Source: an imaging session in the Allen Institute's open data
# Inhibitory neurons in visual cortex hold their orientation preference for an hour while their code for the position of vertical stripes turns over

Inhibitory neurons are often pictured as the averagers of mouse visual cortex, pooling their neighbours' activity and returning a general brake. In this mouse, early in learning a visual task, many were far more particular. They distinguished vertical from horizontal stripes, and they also distinguished two gratings of the same orientation that apparently differed only in where the stripes fell.

That finer code had a lopsided fate. For horizontal stripes it lasted the whole hour. For vertical stripes it was reliable in the first half hour and reliable in the second, yet the two versions were unrelated. The likeliest cause, though an unmeasured one, is a sideways shift of the eyes. The same tissue held two other surprises: neurons, commonest at one depth, that rebound a quarter of a second after each grating vanishes, and bright, nearly silent cells that look like astrocytes.

## The circuit and the task

The upper layers of primary visual cortex (V1) contain several families of inhibitory neuron. Parvalbumin cells inhibit the bodies of excitatory cells, somatostatin cells inhibit their dendrites, and VIP cells mainly inhibit other inhibitory cells. A fourth family, which includes neurogliaform cells, dominates the outermost layer. This six-month-old male was bred to make the calcium indicator jGCaMP8s in all inhibitory neurons, so the families are mixed and unidentified here.

The recording follows 763 presumed inhibitory neurons in eight planes, 51 to 303 µm deep, in one column 400 µm wide. Each plane was imaged 10.7 times a second. Activity is given as ΔF/F, the change in fluorescence relative to a cell's baseline.

A static grating appeared for 250 ms every 750 ms, with grey in between, 4,806 times in all. After a run of at least ten identical flashes it turned by 90°, and a prompt lick earned water. This is the first stage of training in which a grey gap separates the old picture from the new. There were four gratings, two vertical and two horizontal. The members of each pair were half a turn apart, which should leave the orientation the same and displace the stripes. The images were not available, so this geometry is inferred from the logged angles.

In the first half hour the mouse caught 80 of 92 changes and licked at 17% of repeated flashes. It then gradually gave up, catching 5 of 80 changes in the last quarter hour. It ran for 73% of the session. No pupil or gaze measurements were available.

## Inhibitory cells favour vertical stripes, and the mouse favours horizontal

Sixty percent of the neurons preferred one orientation, against 0.1% when the grating labels were shuffled. Most preferences were modest, but in 15% of cells the difference exceeded 20% ΔF/F. Cells within 40 µm of each other were hardly more alike than any others in their plane.

Vertical won by 337 cells to 120. The imbalance was steepest near the surface, at 133 to 20 in the top three planes and 204 to 100 below. During running, mean activity was about 20% ΔF/F under vertical gratings and 15% under horizontal ones. The bias lay largely in a sustained level that bridged the grey gaps. Judged only by the rise that each flash added, fewer cells were selective, and they split 88 to 81.

The mouse leaned the other way. It caught 60% of changes to horizontal and 38% of changes to vertical, and its median lick came sooner for horizontal, at 309 against 343 ms. The lean was there in the first ten minutes, and as the mouse lost interest it abandoned the vertical changes first.

One guess is that stronger inhibition makes vertical gratings less conspicuous to the rest of the brain. The session gives that idea little further support. Within an orientation, the size of the inhibitory response did not reliably predict a miss. Inhibitory cells may simply be echoing a vertical bias in their excitatory input.

## The code for stripe position lasts on one axis and turns over on the other

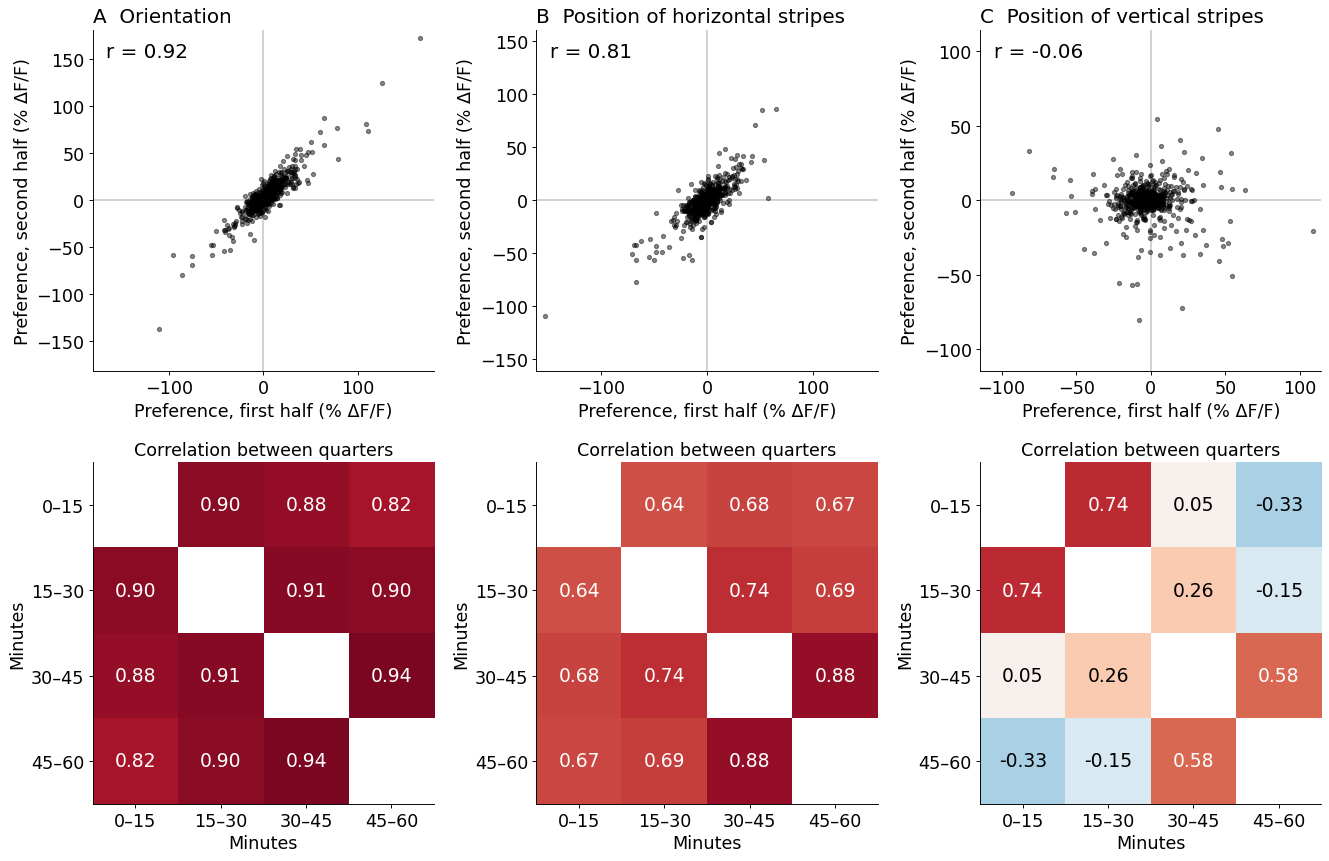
In the upper panels each dot is a neuron, and its preference is the difference between its activity under two stimuli. The lower panels compare the whole pattern of preferences between quarters of the hour.

In the first half hour, 193 neurons distinguished the two horizontal gratings and 147 distinguished the two vertical ones. At every depth, 45–64% of neurons showed a position preference at some point. Strong ones, above 25% ΔF/F, were commonest at 202 µm, in 32% of neurons against 11% elsewhere. Relative to each cell's own mean activity, however, selectivity was as marked at 170 µm as at 202 µm.

A cell that pooled many inputs at random would average stripe position away. These cells are probably dominated by a few inputs, or by inputs whose light and dark subfields line up. Because the genetic label appears to have strayed into glia, it is also possible that some are excitatory cells.

Orientation preferences in the two halves of the session correlated at 0.92, and position preferences for horizontal stripes at 0.81. For vertical stripes the correlation was −0.06. Of the cells that began with a horizontal position preference, 94% kept its sign. For vertical stripes the figure was 50%, a coin toss.

The vertical code was reliable while it lasted. Separate runs of flashes within each half gave patterns that correlated at 0.83 and 0.78. Population activity identified the vertical grating in 95–97% of held-out runs from the same half, but in only 60–70% from the other half. The horizontal gratings were identified perfectly either way. By the last quarter hour the vertical pattern had partly inverted, correlating at −0.33 with the first quarter.

Failing cells or sliding tissue would have damaged both axes, and the focus moved less than 3 µm. Among 36 neurons that began with both preferences, 33 kept the horizontal one and only 16 kept the vertical one. The contrast also held in uncorrected fluorescence and within a narrow range of running speeds.

Gaze would explain it neatly. In head-fixed mice, rapid eye movements are largely confined to the horizontal axis (Zahler and colleagues, 2021). A sideways shift slides a receptive field along horizontal stripes, changing nothing, but carries it across vertical stripes, exchanging light for dark. A cell should then gain on one vertical grating what it loses on the other. At 202 µm the changes for the two vertical gratings were opposed, correlating at −0.36. Across all planes the opposition was weak, with a rank correlation of −0.14, and other kinds of turnover could produce it too.

Gaze therefore remains an inference. The number of cells selective for vertical position also fell by about half, as expected if the eyes kept moving in the second half hour. The largest turnover came as the mouse began to disengage. Other work has shown that behavioural changes can pass for drift in a neural code (Sadeh and Clopath, 2022). Here a code could have turned over completely in half an hour without any synapse changing.

## Different cells fill the flash and the gap

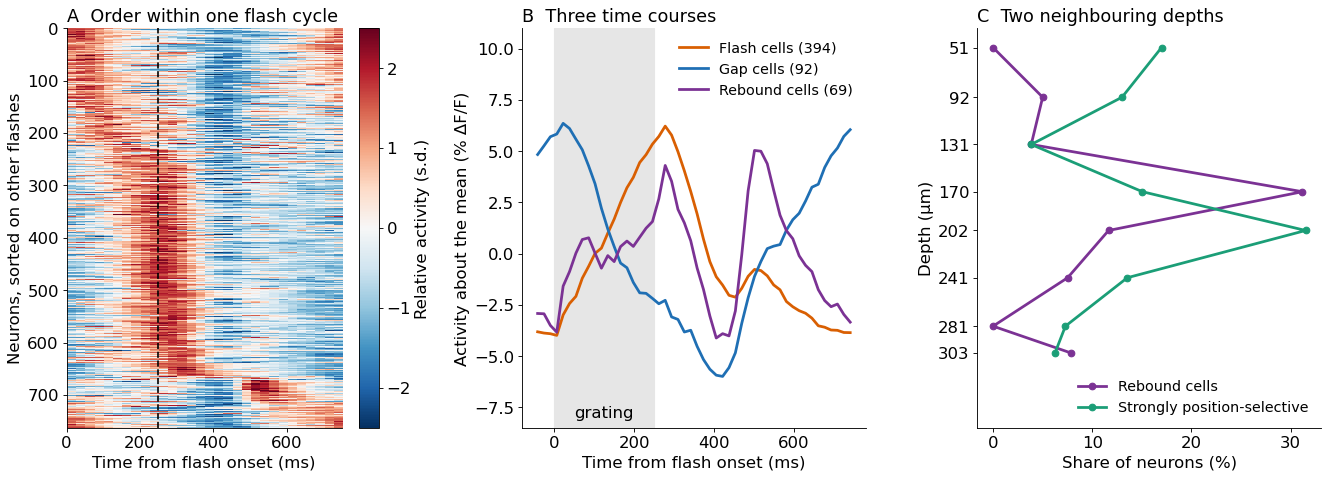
Eighty-four percent of the neurons followed the flash cycle with a repeatable time course. About half of all cells, 394, brightened through the grating and peaked just after it ended. Another 92 did the reverse. These gap cells climbed through the grey interval, peaked as the next grating arrived, and then fell.

Such a climb can look like anticipation of a possible reward. Yet it measured 11% ΔF/F while the mouse was working and 10% after it had quit. It persisted at 7% when the mouse stood still. It therefore needs neither engagement nor running, and recovery from suppression by each grating is the simpler account.

VIP cells are known to ramp between familiar images in the later, natural-image version of this task (Garrett and colleagues, 2020). This session shows a similar pattern already present with gratings. The gap cells were somewhat commoner in the lower four planes, at 11–17%, than in the upper four, at 5–10%. They may be VIP cells, but depth cannot decide this, because all the planes lie in or near the upper layers where that family is common.

## Some cells rebound after the grating ends, most often at one depth

After each grating disappeared, activity dipped across the column, reaching a low about 180 ms later. Even the gap cells dipped before they began to climb. Then 69 neurons, many of them also flash cells, jumped by about 8% ΔF/F and fell back, all while the screen stayed grey.

The end of the grating set the timing. Flashes happened to vary in length by one screen refresh. For flashes lasting 233, 250 and 267 ms, the rebound was half risen at 454, 472 and 495 ms after onset. It thus followed the offset by a nearly fixed 220–230 ms. Differences like these are more trustworthy than the absolute times, which probably run a few tens of milliseconds short.

Rebound cells made up 31% of the neurons at 170 µm and 6% elsewhere. The plane at 202 µm was scanned at the same instant and held 12%, mostly on one side. Even so, more than half of all rebound cells lay outside the 170 µm plane, and the mesh of fibres between the cells rebounded weakly from there down to 303 µm. The rebound appeared early and late in the session, and whether the mouse ran or stood, which argues against a movement artefact.

The spacing between the offset peak and the rebound corresponds to roughly 4 Hz. Familiar gratings are known to evoke oscillations near 5 Hz in mouse V1 (Gao and colleagues, 2021). The rebound may be one cycle of such ringing, in which a shared pause is followed by renewed excitation. Why it should favour one depth is unknown, and a single plane cannot establish a distinct sublayer.

## The cells report a change whether or not the mouse does

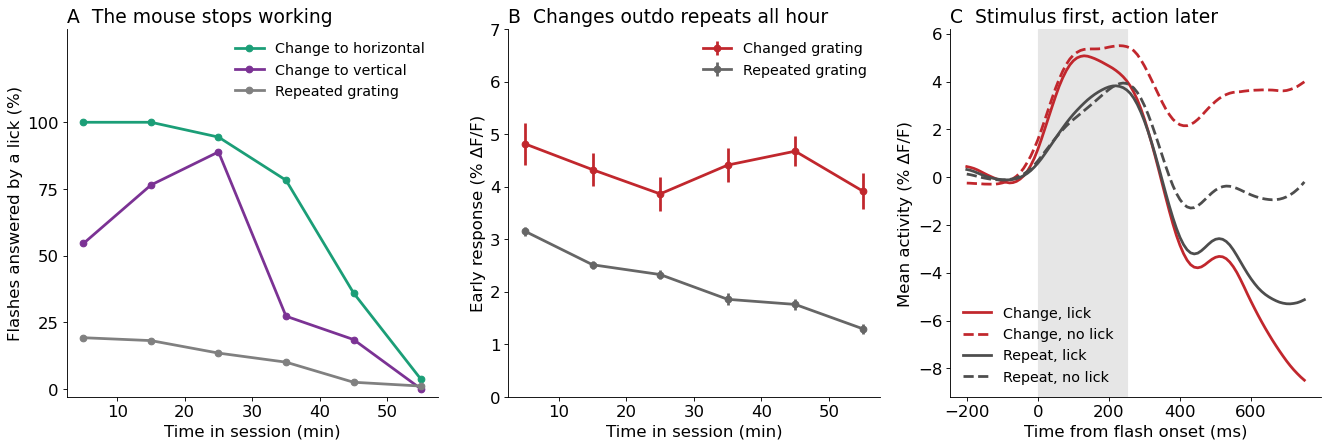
A new orientation drew a larger early response, measured over the first 150 ms and so well before the typical lick. In the first half hour, during running, the population rose by 4.4% ΔF/F for a change and 2.7% for a repeat.

This response was indifferent to the decision. Across the session it averaged 4.3 ± 0.2% on caught changes and 4.6 ± 0.3% on missed ones (mean and standard error). Repeats that provoked a mistaken lick gave 2.4%, and repeats that were correctly ignored gave 2.5%.

The pattern across cells separated single changes from repeats with a score of 0.96, where 0.5 is chance and 1 is perfect. The same pattern scored 0.95 in the last quarter hour, when the mouse ignored nearly every change. For mistaken licks it scored 0.49. The mouse's errors therefore left no sign in this early inhibitory signal, and they probably arose later or elsewhere.

The response to repeats did fade, from 2.7% to 1.3% in the last quarter hour, or from 2.3% to 1.4% for flashes equally far into a run. The response to changes moved from 4.4% to 3.9%, a fall too uncertain to distinguish either from zero or from that of the matched repeats. Changes thus stood out at least as well once the mouse had stopped using them. The fading of repeats was steady and began while performance was still good. That favours slow habituation, although a gradual fall in arousal could do the same.

The change signal may come from stimulus-specific adaptation, in which repetition tires some inputs and a new grating switches on rested ones. In 189 strongly tuned cells, a change to the preferred orientation doubled the response, from 4.5% to 9.1%, while a change to the other gave 0.2%. But the first started from a level of about 10% ΔF/F and the second from a decaying 39%, which could itself create much of that contrast. Cells with no orientation preference also nearly doubled their response, from 1.9% to 3.6%, and did so for changes in either direction. They could be pooling rested inputs of both orientations, or receiving a general signal that something has changed.

## The previous grating lingers for seconds, probably as leftover calcium

After a change, the old grating remained legible in the population's fluorescence. Three seconds and five flashes into a vertical run, the cells still revealed which of the two horizontal gratings had come before, with a score of 0.91. By then the trace had shrunk to 18% of its original size. By six seconds the score had fallen to 0.60.

The new orientation built up just as slowly. After ignored changes, the tuned cells' overall fluorescence still favoured the old orientation during the first flash cycle and took about five seconds to settle. Meanwhile the selective increment added by each flash shrank, from 12% ΔF/F to 8%, then 6%, and finally about 5%.

A level that rises while its increments shrink is what calcium accumulating between flashes would produce, with or without adaptation. In spiking estimated from the fluorescence, the new orientation took over on the very first flash, and the score for the old grating dropped at once to about 0.65. Most of the lingering trace is therefore probably leftover calcium, and it does not establish a memory held in spiking. Having caught the last change did not measurably alter the response to the next.

## Stopping lowers activity in nearly the whole population

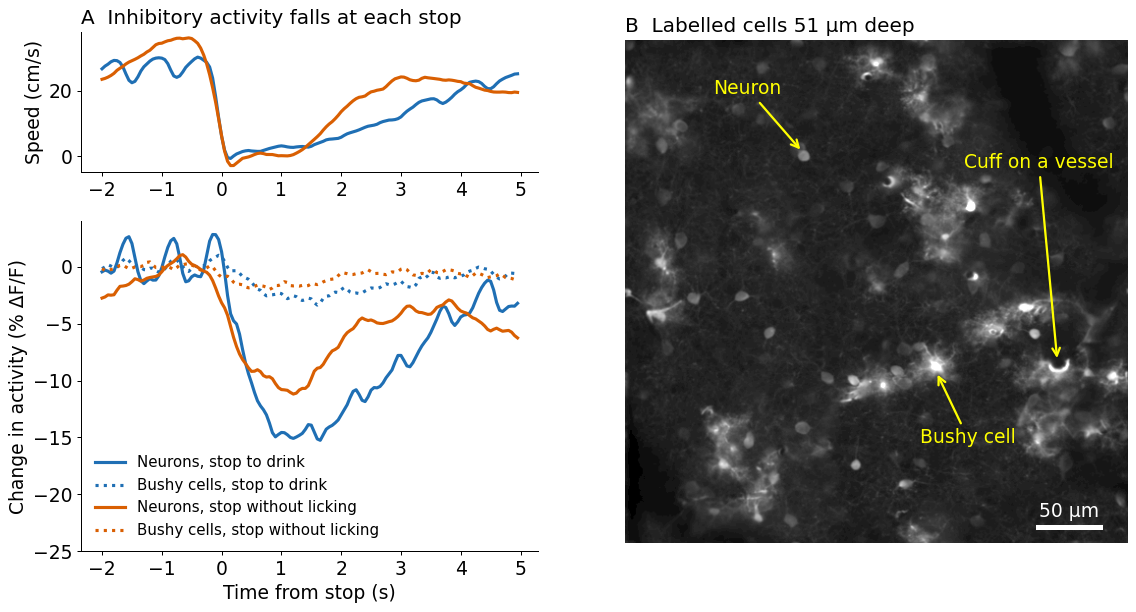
The largest shared event after a caught change was a fall in activity. When the mouse stopped to drink, 85% of the neurons dimmed reliably and about 1% brightened. The mean drop was 14% ΔF/F, roughly three times the size of the early change response.

Most of this fall did not need water. In 85 stops with no licking, 71% of the neurons dimmed and again about 1% brightened, with a mean drop of 10%. The same cells fell furthest in both kinds of stop, with a correlation of 0.71. The fall appeared at every depth and was half complete within 0.2–0.4 s. The extra drop during drinking could reflect reward, but the unrewarded stops came mostly later in the session, so the comparison is imperfect.

A well-known model holds that running excites VIP cells, which then silence somatostatin cells. That predicts a sizeable group that brightens at each stop, and no such group appeared. The result agrees with Pakan and colleagues (2016), who found that running raises activity in all three major families during visual stimulation. A shared loss of excitatory or neuromodulatory drive is the probable cause. Running and arousal cannot be separated here.

## Some labelled cells look like astrocytes

Scattered through the planes were bright, bushy structures a few tens of micrometres across, some with cuffs around what appear to be blood vessels. This is the shape of astrocytes, which the genetic label was not meant to mark. Of 1,173 automatically outlined objects, 273 lay in these bright patches. None of them is counted among the neurons above.

The bushy cells were bright but nearly inert. Of 130 outlines in the brightest patches, 3% ever raised their uncorrected fluorescence by half for about a second, compared with 44% of neurons. When the mouse began to run, they gained about 2% ΔF/F while neurons gained 13%. They showed no delayed surge, although cortical astrocytes are known to raise their calcium during locomotion (Fedotova and colleagues, 2023). At stops they dimmed by only 2–3%, which also argues that tissue movement or blood flow contributes little to the neurons' much larger fall.

Their identity rests on shape alone. Stray activation of the genetic label in glial precursors could have produced them. Their silence might mean that the indicator is saturated or is buffering their calcium, or that near-constant running had blunted their response. Whether their presence alters the neighbouring circuit is something one hour in one mouse cannot settle.

